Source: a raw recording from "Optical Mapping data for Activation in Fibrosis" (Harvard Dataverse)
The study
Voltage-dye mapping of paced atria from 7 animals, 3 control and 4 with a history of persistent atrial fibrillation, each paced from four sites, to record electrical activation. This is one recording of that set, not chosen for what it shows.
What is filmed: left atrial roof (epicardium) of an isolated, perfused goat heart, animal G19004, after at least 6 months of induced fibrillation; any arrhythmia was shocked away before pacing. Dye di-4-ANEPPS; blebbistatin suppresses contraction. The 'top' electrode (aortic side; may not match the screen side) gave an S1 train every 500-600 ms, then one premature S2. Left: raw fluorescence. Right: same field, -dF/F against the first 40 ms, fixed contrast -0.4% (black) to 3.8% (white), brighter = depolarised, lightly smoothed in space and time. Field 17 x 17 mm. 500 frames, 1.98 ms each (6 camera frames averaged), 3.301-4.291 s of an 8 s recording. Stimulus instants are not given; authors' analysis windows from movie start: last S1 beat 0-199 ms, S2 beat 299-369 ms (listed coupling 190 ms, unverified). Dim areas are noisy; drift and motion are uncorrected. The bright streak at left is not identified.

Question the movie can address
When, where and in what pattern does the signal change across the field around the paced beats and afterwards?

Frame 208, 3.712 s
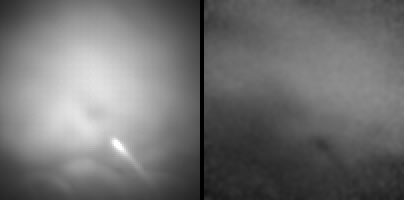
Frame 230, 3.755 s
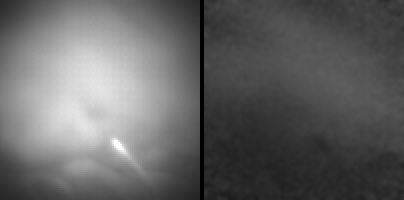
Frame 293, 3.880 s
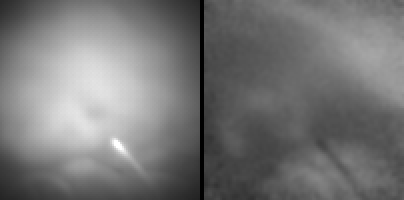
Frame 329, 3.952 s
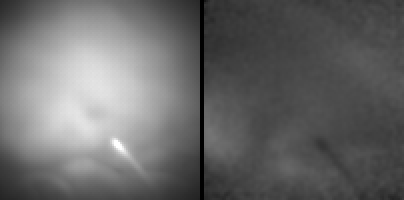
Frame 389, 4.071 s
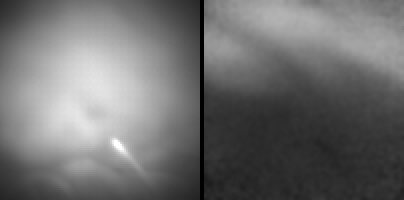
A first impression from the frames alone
A second front seems to enter from the far edge during the third wave. Seen: while the main front nearly stalls, a small patch appears at the far corner beyond the streak by 3.866 s. By 3.880 s a convex active area spans the far edge around the streak, and by 3.894 s separate patches are active nearer mid-field and at the opposite flank. Tissue between these and the main front remains dimmer. Inference: excitation may come round the outside of the field and travel back toward the entry edge, as a macroscopic circuit would require, or it may rise from a deep layer. The notes describe only patches beyond the front, not an inward-moving order. The region is dim, so the order is uncertain.

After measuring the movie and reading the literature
Skipped heart region lights up from behind
In one recording of a goat atrium, the region that a premature wave failed to reach was excited one beat later from near the opposite corner, spreading back toward the stalled main wave; it was skipped again on the next beat, and the far-corner activity began again on the one after.

What could not be tested comes first. The recording sees one surface, gives no stimulus times and ends nine frames into the fifth beat's far front. The route and the cause of block are therefore inference, and everything rests on one animal and one recording.

The second front itself is real. On beat 3 the main front dies across mid-field, while from frame 283 a spot near row 93, column 80 depolarises and spreads along the far edge, then left and up. It is disconnected from the main front at every threshold tried. Arrival times in the far third run inward, opposite to the last S1 beat, and this survives in raw, unsmoothed fluorescence (-0.092 frame/row, 95% -0.129 to -0.060). Display smoothing, clipping or six-frame averaging could not produce a 19 ms ordered spread with raw dimming many times the noise. The excerpt does limit beat 5: its far front starts at the same place, but its direction is not established.

The pattern alternates. Of 1,500 far-left pixels, 1,364 fail on beat 2, fire on 3 and fail on 4; of 1,575 entry-left pixels, 1,528 do the reverse. The far-right is mixed (784 of 1,500). A rate limit fits, since far tissue fails after about 235 ms and fires after about 460 ms. But it looked 70% repolarised about 100 ms before it failed, so ordinary refractoriness alone is not enough.

How excitation reaches the corner is open. It did not come down the visible right edge. The site is also locally early in the one S1 beat, at 50-80% rise but not 30%. In beat 3 the earliest point shifts to the border rows at most other levels, so deep breakthrough and entry from just outside the frame are about equally likely. A slow mid-field patch begins still earlier (about frame 278) and its source is unresolved; the corner is not the only onset site.

The macroscopic circuit is not supported. The inward wave ends in view, about 119 ms pass without sustained activity, and the entry fires after 2 of 2 beats without a far front. An outside loop cannot be excluded.

None of five other movies shows it, though only three have enough beats to test. The source paper, read in text, stops at S2. Block after premature beats and breakthroughs are known. What is left as new is the alternation of the blocked side with rear entry, not found in open papers searched; the cited goat S1-S2 study could not be opened.

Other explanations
(a) Macroscopic circuit returning to the entry edge: about 15%. For: self-sustained beats after S2, reversed direction. Against: the inward front ends at 302-304, about 119 ms follow without sustained activity in the field, and the entry also fires after 2 of 2 beats (2 and 4) that had no far front. An outside loop is untestable here.
(b) Independent focus near the far corner: about 10%. For: focal onset at one site; the lag after the top-right entry is not constant (19 frames in beat 3, 14 in beat 5, about 12 in S1). Against: activity only on alternate beats, and the site is early in S1 too.
(c) Continuous surface path inside the field from the main front: about 5% for the corner spot, disconnected at every threshold tested. For the mid-field patch it is open: by eye it seems linked to the main front, but the component test joins it to the second front, not the main one, at 0.015-0.03. It may be slow conduction or a second breakthrough.
(d) Artefact: about 2%. The raw panel dims -0.81 (SD 0.04) at (93,82) and -2.85 (SD 0.06) at (85,40) and keeps the gradient.
(e) Simultaneous firing: excluded by the 9.6-frame (19 ms) spread.

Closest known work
Nearest opened: PMC8496790 (opened): same preparation, S2-induced slowing and lines of unidirectional block. Left as new: the beats after S2, the reversed far front, and alternation of the blocked side.
PMC7047215 (opened): epicardial fibrosis in models raises layer dissociation and breakthroughs; cites outer-layer fibrosis in goats. Same candidate route; differs: fibrillation, model and human right atrium.
PMC7074567 (opened): human ectopic beats increase endo-epicardial asynchrony and may allow intramural re-entry. Differs: right atrium, no alternation.
Abstract only: PMC6072874 (goat AF patterns not stable or recurrent), PMC4533242 (block line leading to re-entry, ventricle), PMC11969084 and PMC12328907 (human roof circuits through epicardial bundles).
PMC4729779 (goat S1-S2 re-entry, cited by the source) could not be opened, so it was not excluded.

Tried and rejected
Tests that cannot be run: endocardial or panoramic mapping; stimulus timing (not given); more beats in this animal. Tests that went against the reading: beat-5 inward gradient (not established); a robust in-field minimum for beat 3 at 70% rise (27% of noise resamplings) and beat 5 (54-67% of... resamplings at the two levels: 60% and 67%); repeat in other movies (0 of 5); plain refractoriness from repolarisation times. Withdrawn from the first version: that the mid-field patch is explained by the main front; that breakthrough is favoured over an edge entry; that entry intervals were "234-107 frames" (they are 112, 109, 116, 97). Peak-slope maps alone mislead where beat 3 is biphasic; the first-activity detector fired on edge noise at frame 259; global slope-peak detection over-counted in noisy movies.

